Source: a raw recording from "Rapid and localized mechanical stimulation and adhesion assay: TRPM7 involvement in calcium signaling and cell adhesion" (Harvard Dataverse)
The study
The authors vibrate a glass probe on the gel beside single human umbilical vein endothelial cells (HUVECs) and record intracellular calcium. One series varies the gel coating (full, low or no fibronectin); another compares TRPM7 siRNA with non-targeting siRNA.

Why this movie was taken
It belongs to the coating series, in the full-coating control condition: 20 kPa polyacrylamide, Sulfo-SANPAH-activated, fully fibronectin-coated, no siRNA, 37 °C. Left: DIC. Right: same field, YPet/ECFP ratio of the Cameleon sensor (higher = more calcium), log scale: blue <=1.5, cyan 2.0, green 2.7, yellow 3.7, red >=5. Brightness follows sensor fluorescence; colour in dim areas is unreliable. 40x widefield, about 0.4 µm per pixel (inferred). 19 unevenly spaced frames, at 0, 30, 60, 90, 120, 150, 249, 254, 261, 268, 277, 287, 296, 305, 335, 365, 395, 425, 455 s. The stimulus (about 207 Hz, probe nominally 6 µm from the cell edge, then lifted) falls in the unfilmed gap between frames 6 and 7; its exact time and the probe's position are not logged. Fluorescence is smoothed and background-subtracted, without bleach or drift correction.

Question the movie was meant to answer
Does the calcium ratio differ before and after the stimulus and, if so, where, when and for how long?

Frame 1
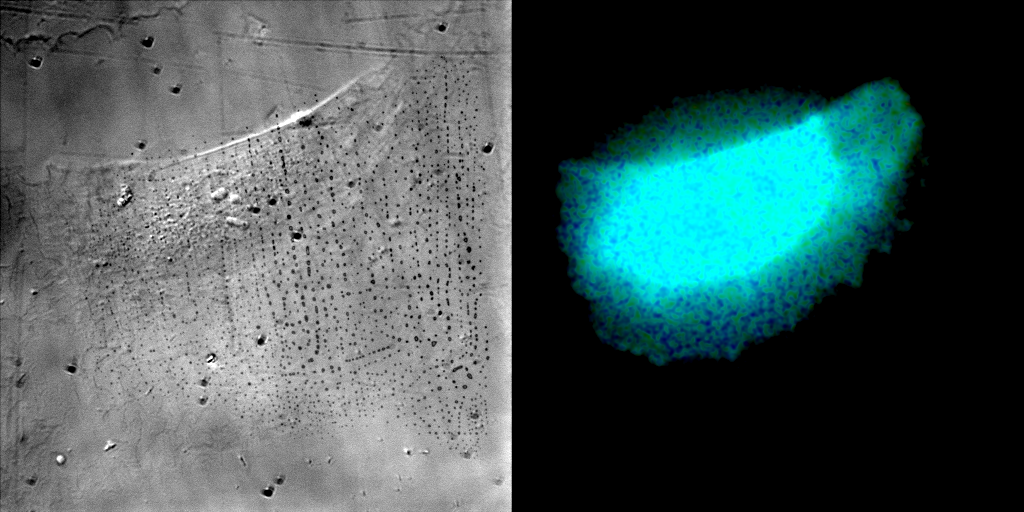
This single endothelial cell keeps cytosolic calcium low by pumping it out across the plasma membrane and into the ER, so opening channels in either membrane can raise it quickly. It grips the fibronectin on the soft gel through integrins, which couple the gel to the contractile actin cytoskeleton. Vibration of the gel should therefore reach the cell through its adhesions. In other work, such force opens mechanosensitive channels, with TRPM7 the candidate in this study, and can also trigger store release. Cameleon reports the result: calcium-bound calmodulin folds onto its M13 partner, bringing ECFP and YPet closer and raising the ratio.

The cell is now well spread and apparently at rest. Its smooth, inward-curving margin suggests a contractile actin bundle pulled taut between adhesions, though neither is labelled. Organelles make the cell body granular near that margin. The ratio is close to 2 throughout the body, with no hot spot or wave; the body's brightness reflects more sensor in a thicker region, not more calcium. The thin periphery is too dim for its speckle to count as local signalling, and the faint glow beyond the curved margin is probably out-of-focus light. Later frames must show whether this baseline is steady.

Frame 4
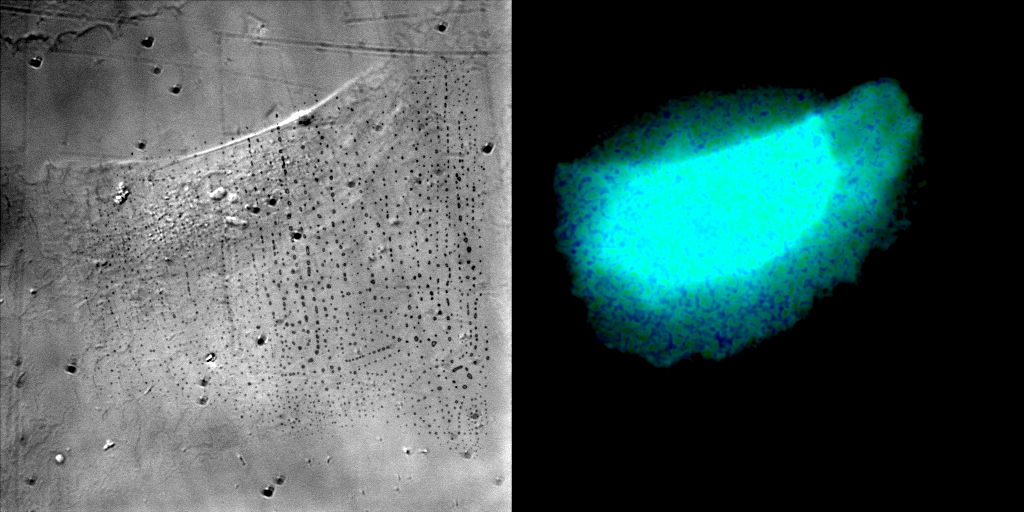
The unstimulated cell is holding its calcium near baseline, so leak into the cytosol and removal by pumps must be almost balanced. Through the fourth recorded frame (90 s on the acquisition schedule, not 76 s), the body's ratio stays close to 2, with no transient, hot spot or travelling wave. At most it creeps up evenly across the body, by less than 2%. A small shift in leak or pumping could do this, but so could ECFP bleaching faster than YPet, which raises the ratio without any calcium change. I would therefore treat it as possible baseline drift.

The curved margin keeps its position and shape, so tension and adhesion appear balanced there. The spread edge on the opposite side is livelier: one stretch has drawn in by about 2 µm, while the edge near the other end has crept out by about 1 µm, as in slow lamellar remodelling. The cell does this without a visible calcium spike, though 30 s sampling could miss a brief one.

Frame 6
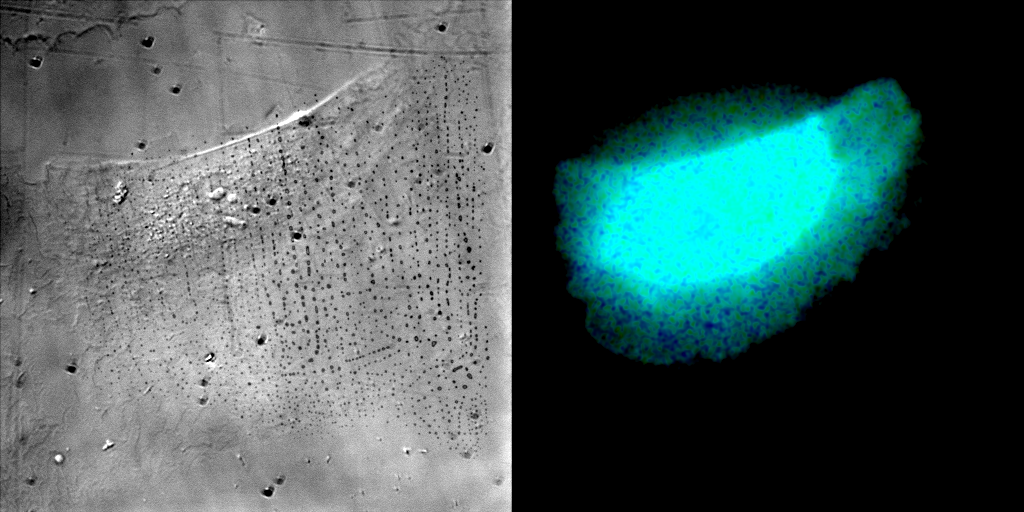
The cell is still at rest, with calcium entry and removal balanced, and this sixth frame (150 s on the acquisition schedule) is the last before the stimulus. The body's ratio stays close to 2 with no spike, hot spot or wave. It does not keep creeping upward: the fifth frame is, if anything, slightly lower than the fourth, and the sixth is no higher. That weakens my earlier suggestion of bleaching drift, which should have continued in one direction, so the small rise was probably frame-to-frame flicker and should not be subtracted as a trend.

The curved margin holds, but the rest of the edge keeps remodelling. Since the start, one stretch opposite the margin has withdrawn by about 3 µm, and the edge near the other end has advanced by about 2 µm. A refractile cluster has shifted roughly 1 µm toward that advancing side. This looks like slow, polarised protrusion and retraction at resting calcium. The two and a half minutes before the gap therefore give a usable calcium baseline: a later rise clearly beyond this scatter would stand out, though its cause would still need to be established.

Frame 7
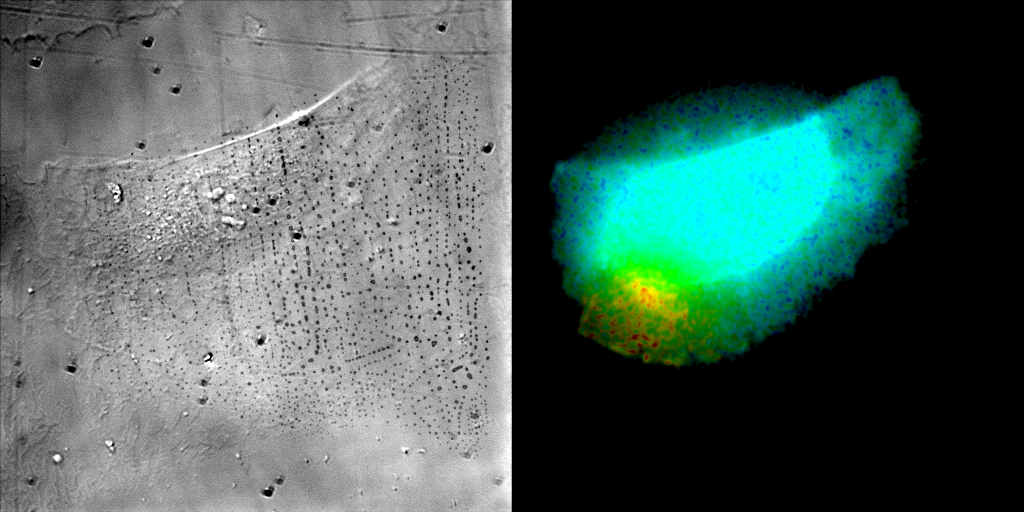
Calcium has risen sharply at one end of the cell while the rest stays near rest. This seventh frame (249 s on the acquisition schedule) is the first after the stimulus gap. In the spread periphery opposite the taut margin and the adjoining border of the body, the ratio has climbed from about 2 to roughly 3.5-4, with speckles near 5 in the dimmest part. About a fifth of the cell is clearly raised; the signal grades to near 2 within the body, and the far end is unchanged. The rise far exceeds baseline scatter.

Calcium entry or store release probably began near this edge, with pumps and buffers limiting its spread. The probe is unlogged, but on the gel just outside this edge a rod-like particle has vanished and a clump has turned during the gap, while particles elsewhere only follow a slight drift of the whole field. The gel surface was therefore probably disturbed here, which fits adhesion-coupled force on the probe's side. Membrane damage or a spontaneous event remains possible.

The neighbouring edge has meanwhile pushed out by about 1-4 µm, continuing its earlier advance. The curved margin still holds, so no whole-cell contraction is evident. One frame cannot show whether the calcium rise is spreading or fading.

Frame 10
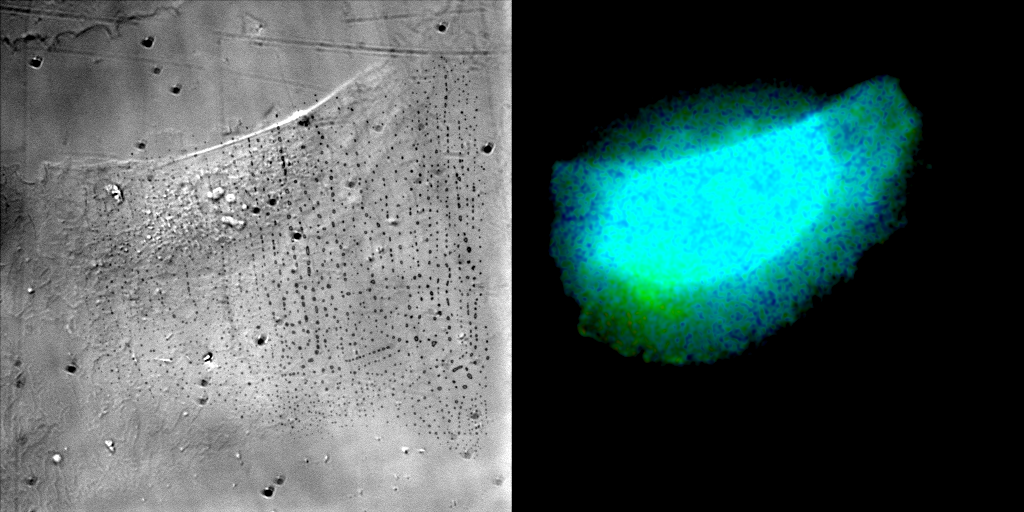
The cell is clearing its local calcium rise, and the signal fades where it arose instead of spreading as a wave. Over about 19 s (249 to 268 s on the acquisition schedule), the ratio at the body's border falls from about 3.5 to about 2.5, leaving roughly a third of the excess over baseline. The raised zone shrinks back from the adjoining body, which settles near 2. A patch remains at the body's border and in the dim periphery beyond it.

Removal therefore now exceeds supply, so entry or store release has probably stopped or greatly slowed. Plasma-membrane and ER pumps could be clearing the calcium, while diffusion into the thicker body dilutes it. The lack of propagation argues against cell-wide regenerative ER release, though an earlier, wider phase could lie in the unfilmed gap. Recovery also makes a persistent membrane tear unlikely; a brief, resealed one remains possible.

The responding edge throws up a bright ruffle about 10 µm long during this decline, so its cortex is active, although edges of this cell were already moving at rest. The taut margin holds position, so no whole-cell contraction accompanies the signal.

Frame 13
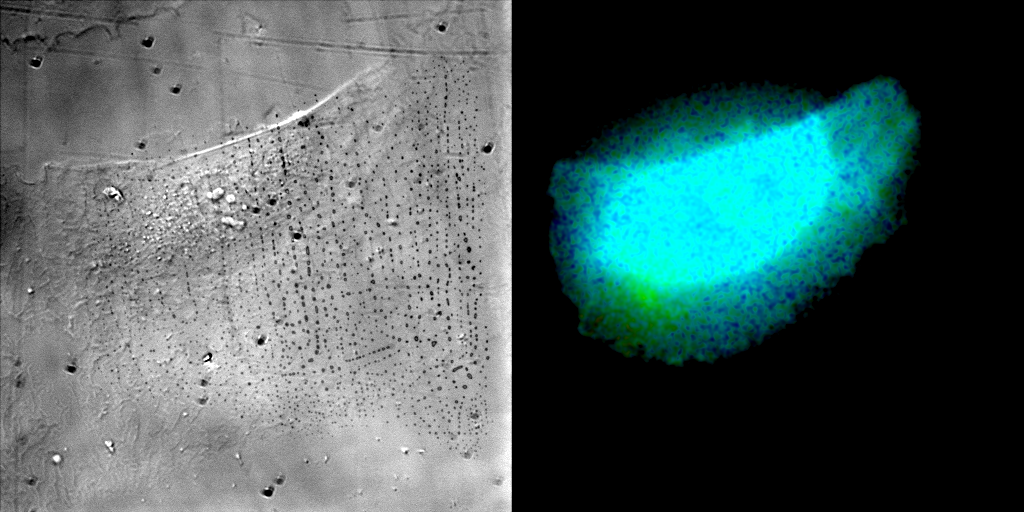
The cell's calcium recovery has slowed to a near-plateau. From 268 to 296 s on the acquisition schedule, a residual patch persists where the body meets the affected periphery, its typical ratio easing only from about 2.5 to 2.4. The clearly raised area still shrinks by about half as its flanks sink into baseline. The rest of the body stays near 2, so the signal is neither spreading nor rebuilding.

Recovery thus has a fast phase followed by a slow one. As local calcium falls, pumps normally work more slowly, but diffusion should also flatten a patch this small within tens of seconds. Its persistence suggests that a weak local supply nearly matches removal, perhaps through channels, store-operated entry, mitochondrial release or a small membrane leak. This weakens my earlier statement that supply had probably stopped, and a minor lasting leak is harder to exclude. A local background error could also raise the ratio in this dim zone.

The taut margin and nucleus hold position, so the cell shows no whole-cell contraction. The refractile cluster still turns and shifts by about 1 µm toward the nearby advancing edge, so movement within the cell continues.

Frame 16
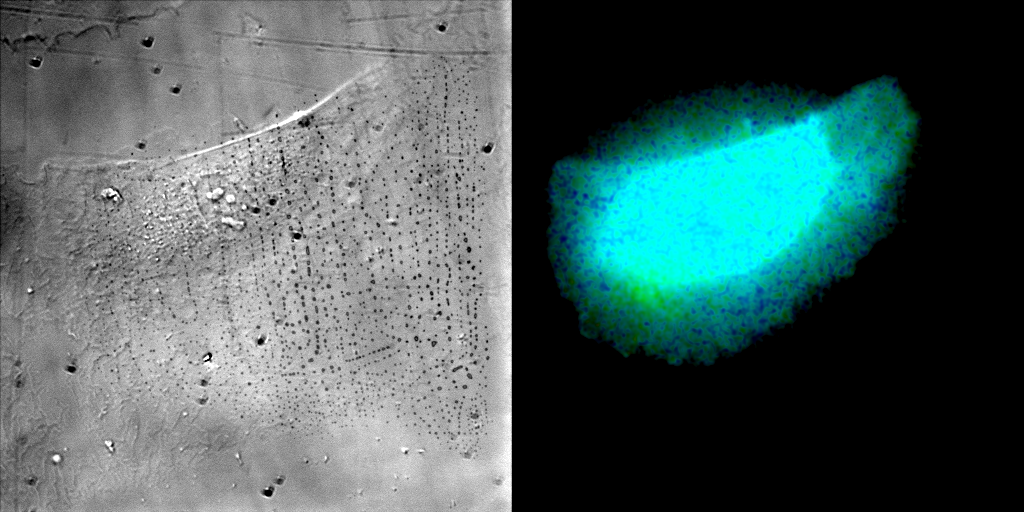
The cell is resuming its slow calcium recovery. The residual patch holds at about 2.4 (peaks near 2.7) through 335 s on the acquisition schedule, then drops to about 2.2 and shrinks markedly by 365 s. Border and outer periphery fade together, leaving a weak remnant across both. The body's slightly higher ratio at 335 s is only about 0.03 above the frames before it, within the range of its resting values, so I would treat it as flicker, not spread.

The weak local supply I proposed is therefore probably declining, letting pumps and diffusion gain. This fits channels closing, stores refilling or a small leak resealing, and makes a constant leak or fixed background error less likely. The local response has now outlasted its first recording by nearly two minutes.

The taut margin still holds, but a sensor-filled projection a few micrometres tall becomes clearer beyond it in the last two frames. A thin ruffled flap lies at the same place in DIC, so the cell has probably sent a real protrusion past the taut edge. It shows no distinct calcium rise and lies opposite the patch, so nothing links the two.

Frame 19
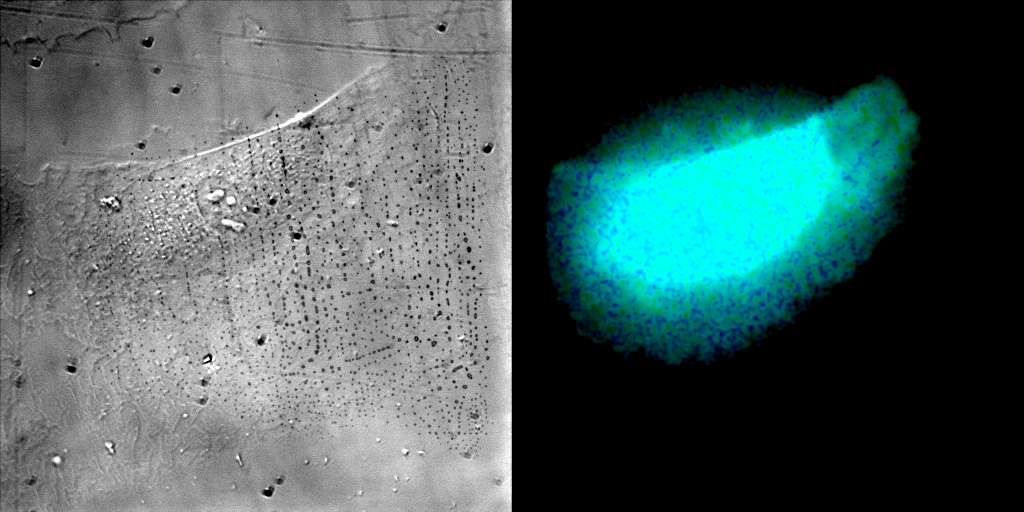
The cell has brought its local calcium rise back to about baseline. On the acquisition schedule, the border remnant weakens from about 2.2 at 365 s to 2.1 at 395 s and is barely visible by 425 s. At 455 s it stands no higher than scatter in the dim periphery, and the body is still near 2. Removal has therefore outpaced the weak local supply, which has probably stopped. This makes a lasting membrane tear or fixed background error unlikely, but cannot separate channel closure from resealing or store refilling.

Across the recording, calcium rose at one edge after the stimulus gap, fell quickly, then lingered for roughly two and a half to three minutes after 249 s. The timing fits a mechanical response, and so does the disturbed gel beside that edge, but without the probe log this does not prove one or implicate TRPM7.

The taut margin never visibly retracts. The projection beyond it is less distinct in the sensor image at 455 s, partly because the focus has shifted, but its ruffled flap remains in DIC and a second flap beside it now carries sensor too. They are therefore probably thin protrusions, not a focus effect alone.

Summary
Pumps and buffers hold a resting endothelial cell's calcium low, while fibronectin adhesions can pass gel vibration to its cytoskeleton and, in other work, to calcium channels. Times below follow the acquisition schedule. From 0 to 150 s the cell balanced entry and removal, with Cameleon's ratio near 2. By 249 s, after the unfilmed stimulus gap, calcium was high in about a fifth of the cell, in the periphery opposite the taut margin and the adjoining body (about 3.5-4, less certain in dim parts), grading to rest elsewhere. Removal cut this to about 2.5 by 268 s. A shrinking patch of roughly 2.4 then lingered at the body's border until 335 s, fell to about 2.2 by 365 s, and was near baseline by 455 s, probably because a weak local supply ended. The taut margin held throughout, so no large contraction accompanied the signal. The rest of the edge was not still: it advanced on one side and withdrew on another, before as well as after the stimulus.

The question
Yes: the ratio differs before and after the stimulus, but this movie answers only partly. Frames 1-6 (0-150 s) give a steady baseline. Frame 7 (249 s) shows the rise in one peripheral region and the adjoining body, while the far body stays near 2. Frames 8-10 (254-268 s) show rapid decline, frames 11-16 (277-365 s) the lingering, then weakening patch, and frames 17-19 (395-455 s) its return to near baseline. The rise therefore lasted at least about two and a half minutes after 249 s. Its onset, true peak, early spread and total duration are lost in the gap. Particles on the gel just outside the responding edge were displaced or turned during the gap, so the probe was probably placed there. Three other fully coated cells of this dataset also show a rise starting at one end after the gap, and two on uncoated gel show no comparable rise, which supports a stimulus response. Without a probe log, an unstimulated control or TRPM7 manipulation here, cause and channel remain unproven. In earlier work with a similar device, calcium-free conditions abolished most responses, and 20% of control cells responded only locally; blocking store release or its trigger made local responses the majority (PMC3203865). This local rise therefore fits calcium entry with little store amplification, though that was not tested here.

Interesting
1. The cell edge beyond one end of the taut margin advances by roughly 3-7 µm after correction for field drift, beginning before the stimulus and stepping forward over the gap. A stretch of edge toward the other end withdraws by about 3-6 µm, much of it before the stimulus. The cell seems to be remodelling in a polarised way, and the calcium rise lies on the advancing side. I am fairly sure of the movements, but the link is a guess. Kymographs with a membrane marker, with the probe placed at advancing or quiet edges, would test it.

2. A refractile cluster turns and moves about 4-5 µm, mostly toward that edge. Real gel particles show that the whole field drifts by about 1 µm, so drift explains only part of the apparent motion; the many dark marks that never move are probably in the optics and cannot serve as a reference. It could be motor-driven vesicle transport or a surface particle carried along. I am confident it moves, but unsure what it is. Lysosome or endosome dyes and nocodazole would help.

3. The slow calcium patch sits where body meets thin periphery. Two other fully coated cells are back near baseline within about 20-40 s of their first post-stimulus frame, so this tail is unusually long. Local ER, mitochondria or store-operated entry could sustain it. I am moderately sure it is real, since it later disappears. Calcium-free medium, ER and mitochondrial sensors, and a membrane-impermeant dye would separate sources from a leak.

